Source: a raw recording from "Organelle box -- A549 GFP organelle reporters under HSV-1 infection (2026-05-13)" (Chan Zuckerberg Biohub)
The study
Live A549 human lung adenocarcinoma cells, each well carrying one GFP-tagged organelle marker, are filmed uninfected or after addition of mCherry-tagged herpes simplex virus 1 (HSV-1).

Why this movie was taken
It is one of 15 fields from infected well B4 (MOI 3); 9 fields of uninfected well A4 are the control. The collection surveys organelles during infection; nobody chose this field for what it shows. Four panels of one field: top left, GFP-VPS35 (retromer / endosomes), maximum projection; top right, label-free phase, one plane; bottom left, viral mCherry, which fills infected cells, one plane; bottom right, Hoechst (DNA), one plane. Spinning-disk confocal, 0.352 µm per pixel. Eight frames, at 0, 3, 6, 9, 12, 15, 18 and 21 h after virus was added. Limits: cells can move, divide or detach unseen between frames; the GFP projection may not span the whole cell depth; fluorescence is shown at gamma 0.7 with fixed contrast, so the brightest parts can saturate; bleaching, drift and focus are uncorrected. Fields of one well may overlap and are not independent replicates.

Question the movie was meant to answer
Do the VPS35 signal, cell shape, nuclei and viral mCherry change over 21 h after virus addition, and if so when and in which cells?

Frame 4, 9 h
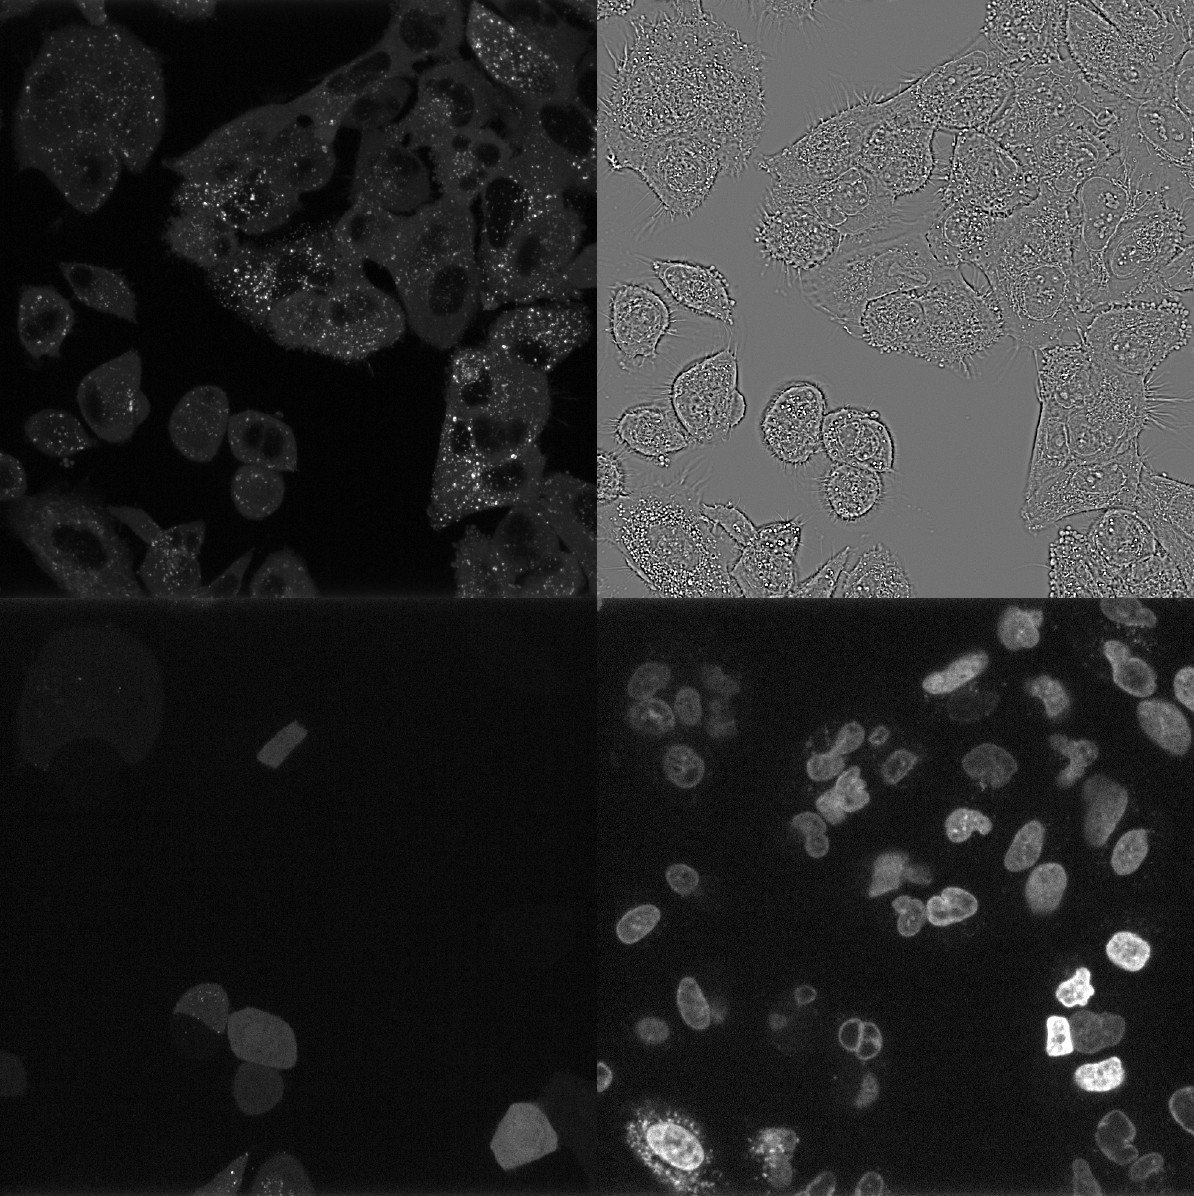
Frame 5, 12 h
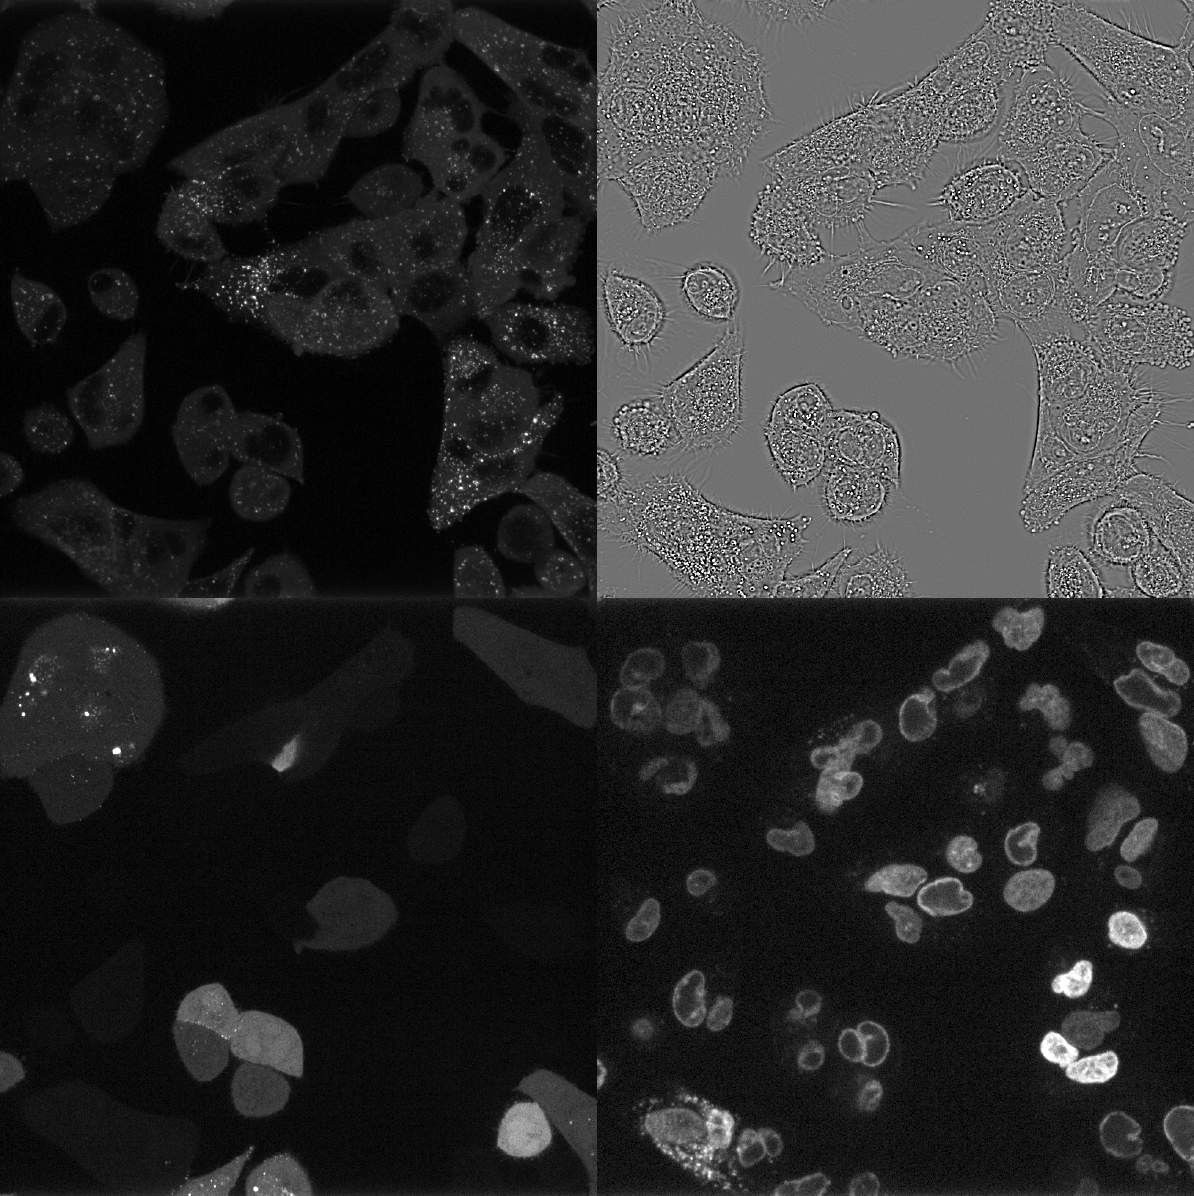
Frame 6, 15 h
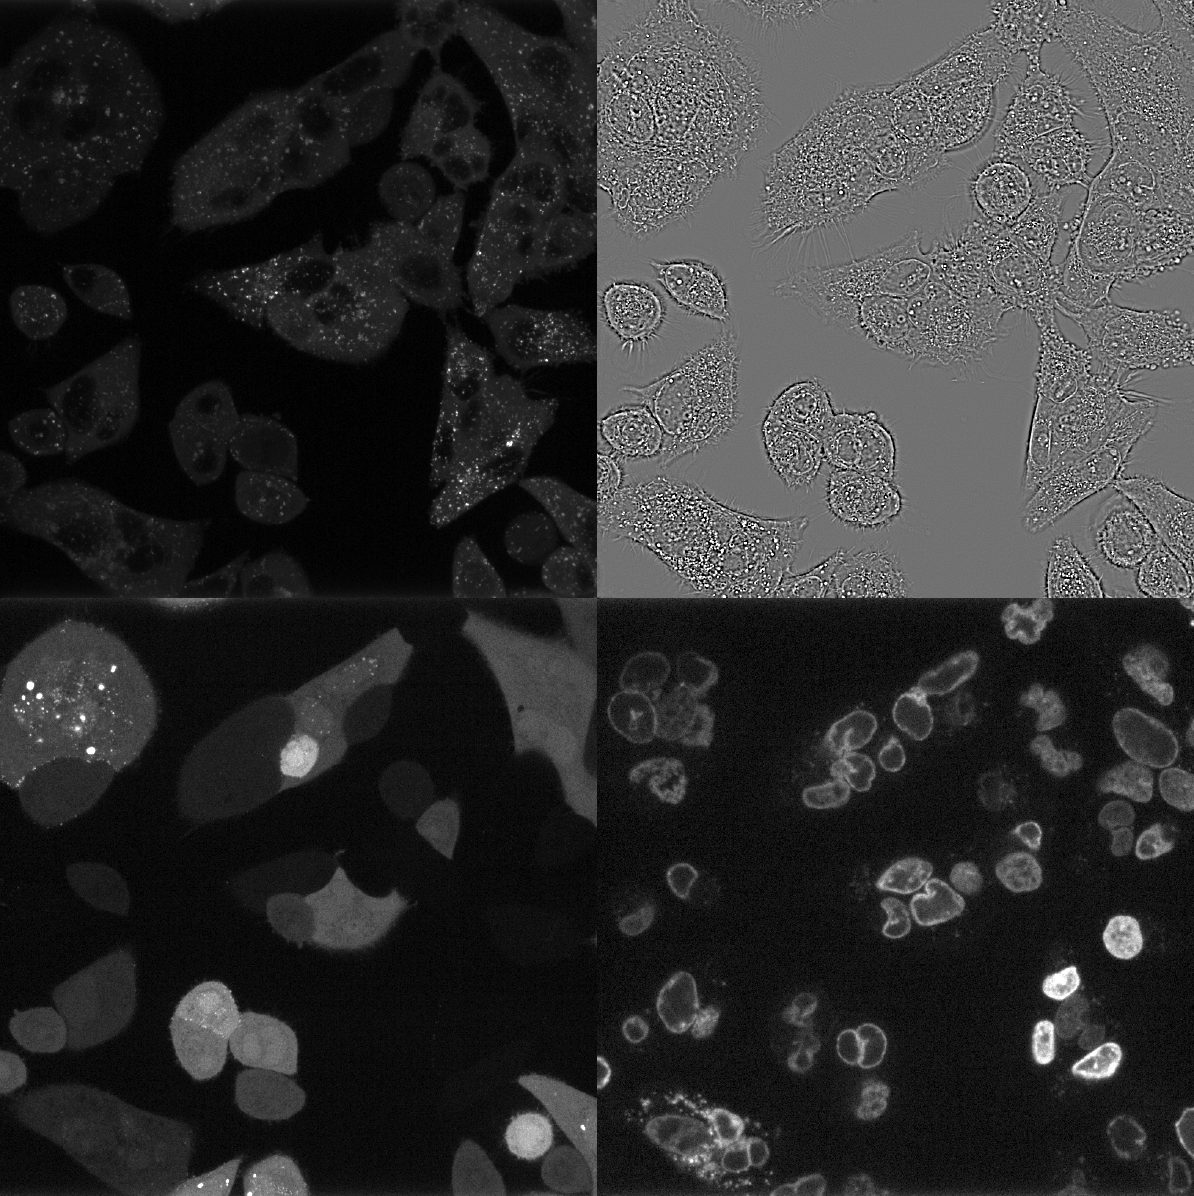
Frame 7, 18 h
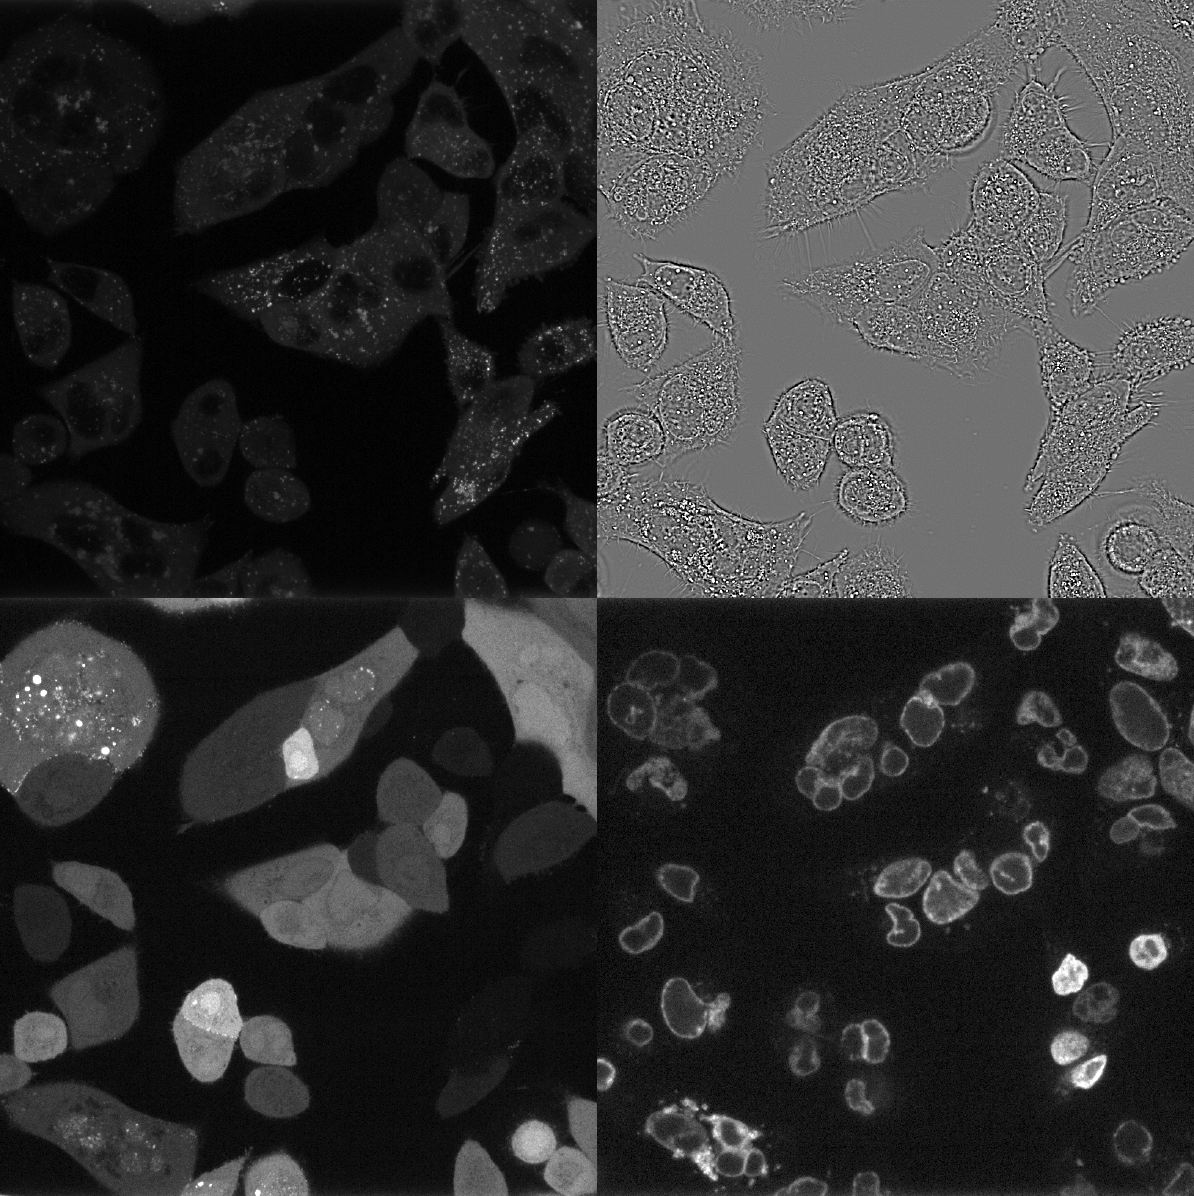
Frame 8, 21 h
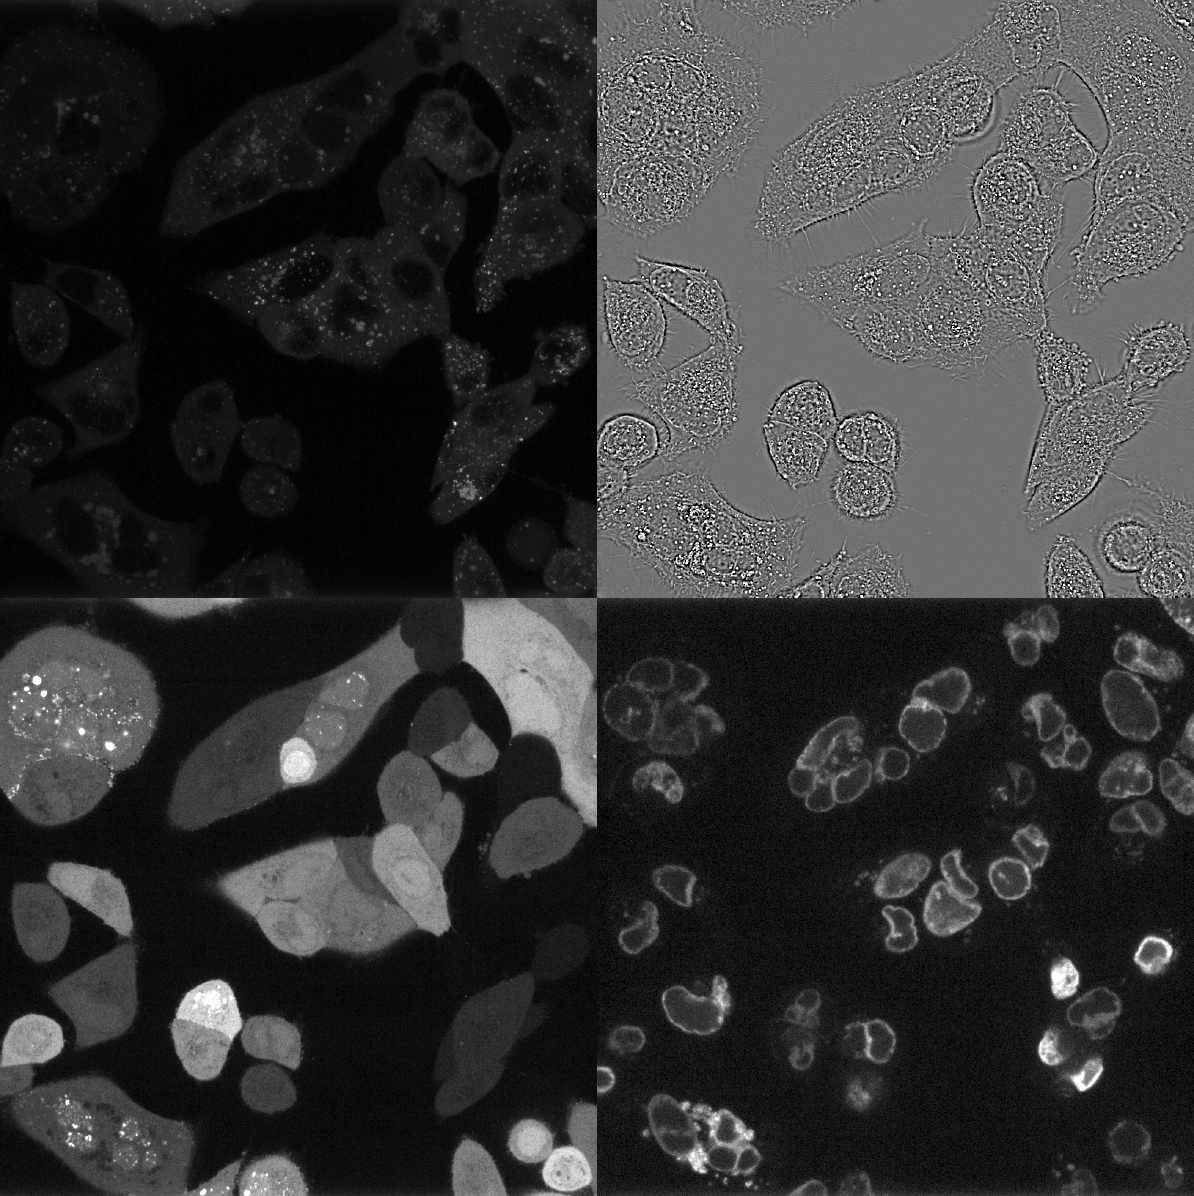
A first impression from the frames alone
Bright mCherry foci follow neither the age of infection nor the level of viral expression. Seen: the upper-left mass fills with bright mCherry foci by 12 h while its diffuse mCherry is modest. The arm's upper half gains foci by 15 h, and the lower-left body by 18-21 h. The trio's binucleate right cell was clearly positive and had hollow nuclei at 9 h, yet it shows no comparable foci through 21 h. The much brighter upper-right and central cells also stay largely smooth. This weakens the earlier note that foci mark the longest-infected cells. Inference: foci may need a particular cell state, such as fusion, retained perinuclear membranes, or lysosomal or autophagic capture of an acid-resistant reporter. They may not be simple assembly sites that scale with viral protein.

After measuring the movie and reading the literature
Viral red specks form in only some nuclei
In 19 of 46 herpes-infected lung cells the virus's red label gathers into bright specks, mostly nuclear in the four cells mapped, and neither brightness nor early appearance of the label predicted which cells; this resembles known clumping of a tagged viral shell protein, but the tag here is not documented.

Limits first: the mCherry is a single plane, infection onset is known only to 3 h, and neither the tag nor the focus contents can be identified here. Foci hidden above or below the plane remain possible.

Herpesvirus DNA replication empties the host nucleus of chromatin, leaving a Hoechst ring in which capsids form. In this field some infected cells gather bright mCherry foci while others, equally hollow and equally red, stay smooth.

The observation holds. The upper-left mass has 42 foci at 12 h with diffuse mCherry of 73 units; the trio's binucleate right cell has none at 9, 12 or 21 h despite 104-302 units. Artificial spots added to that cell were recovered at least 95% of the time. Two corrections: the trio's upper cell has foci at 9 h, and the upper-left mass has its first ones then too.

In four infected fields of one well, 19 of 46 hand-marked cells formed foci: 15 of 36 positive at 9 h and 4 of 10 later. Focus density at 21 h is uncorrelated with mCherry at 9, 12 or 21 h, also in the 43 cells where a typical focus would be seen (rho -0.05 to -0.01). For dim foci only 17 cells are readable, so a moderate effect there is not excluded. Cells are not fixed in type: between 12 and 21 h, 34 of 43 kept their class, 5 gained foci and 4 lost them.

The first reader's explanation is only partly supported. In the four cells outlined by hand, foci are concentrated in nuclei: 34/41, 40/58, 10/11 and 47/69. The arm cell is marginal and was not significant before edge artefacts were removed. A minority of foci are cytoplasmic or at contacts. Clear overlap with VPS35-GFP was not found, although one cell leans that way. Capture in endosomes or lysosomes is therefore unlikely for most foci, without lysosome markers to prove it. Fusion is neither required nor sufficient: two cells with one nucleus have foci, and a body with at least four nuclei is smooth. A weaker link with nucleus number was not tested.

The best fit is a tagged structural protein, probably VP26, aggregating in nuclei. Such aggregates in a subset of cells are published (PMC3432071), and a review calls them dead-end products rather than assembly sites (PMC4664988), which agrees with the reader's narrower point. The identity is inferred, and published dependence on time and expression is not seen with our proxies. What is left as new is that lack of dependence in live A549 cells. A mixed virus stock or host state could explain it; neither was tested. Knowing the construct, z-stacks and a VP5 stain would decide.

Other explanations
1. Mixed virus population (fusion-intact versus diffuse mCherry genomes). About 25%, compatible with the main explanation. For: sharp neighbour differences; 34 of 43 readable cells keep their class between 12 and 21 h (8 speckled, 26 smooth). Against: 9 of 43 change (5 gain, 4 lose). No genome data.
2. Fusion or multinucleate state required. About 10%. For: upper-left, arm and lower-left bodies are multinucleate. Against: 2A and 2C each show one nucleus and have foci; multinucleate 3c (>=4 nuclei) is smooth at 21 h, 85% recovery of 400-amplitude spots. Nucleus number was not scored in all 46 cells, so a partial association is untested. (3a is lobed or binucleate and is not used as evidence.)
3. Lysosomal or autophagic capture. Under 10% for most foci. Against: nuclear location. VPS35-GFP shows no clear excess at foci in 4 cells, though 3e leans positive (2.95 v null -0.05+-1.74); GFP is a projection and VPS35 is not a lysosome marker. May explain non-nuclear foci. LAMP1/LC3/p62 not available.
4. Missed foci out of plane or masked by brightness. About 20% as partial contributor. In-plane masking of typical foci excluded in 43 of 46 cells at 21 h, of dim foci in only 17. Out-of-plane not testable.
5. Infection stage alone. About 10%. Against: 15/36 v 4/10. True stage unmeasured.

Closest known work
PMC3432071 (opened, passages), the nearest: HSV-1 with FP-tagged VP26 forms nuclear aggregates in a fraction of cells (GFP strain 25% of nuclei at 6 h, 70% at 10 h); tendency depends on FP, tag position, cell type and progression; aggregates often lack capsids. Same: nuclear foci in a subset of cells. Differs: known tag, Vero cells in the passages read, rises with time. Left as new: only the live per-cell comparison in A549 showing no detectable dependence on mCherry level or early positivity.
PMC4664988 (opened, passages): review; assemblons are dead-end aggregates, favoured by dimerising tags and expression.
PMC5977239 (opened, passages): HSV-2 VP26-mNeonGreen; cites aggregates and reversion to non-fluorescent virus in earlier strains.
PMC7948757 (opened, passages): gC-mCherry/VP26-eYFP stage heterogeneity; gC is juxtanuclear, not nuclear.
PMC6570482 (opened, passages): ICP4 foci track infection stage; different protein.
PMC12153267 (abstract only): Us11-Venus level against progeny yield; no foci in abstract.

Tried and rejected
- Gradient-watershed segmentation merged or split cells; replaced by hand disks.
- First focus threshold used each cell's own noise and missed speckled cells (3a scored 0 at 21 h); replaced by a noise-intensity fit, which finds 17.
- Otsu nuclear mask failed on hollow nuclei; first hand-outline test counted false peaks along cell edges and a bright neighbour; corrected in a check.
- Dropped: 'near-binary' class, 3a as mononucleate, and 'foci enlarge', which I had not measured.
- Raw-data handling: the mCherry is one plane, so projection or averaging cannot create foci but a single plane can hide them. GFP is a maximum projection, which limits the VPS35 comparison. Gamma was inverted; clipping (526 pixels at 21 h) caps the brightest foci but cannot create them. Size reduction could merge small foci. Control has no such signal. Fields of one well may overlap.

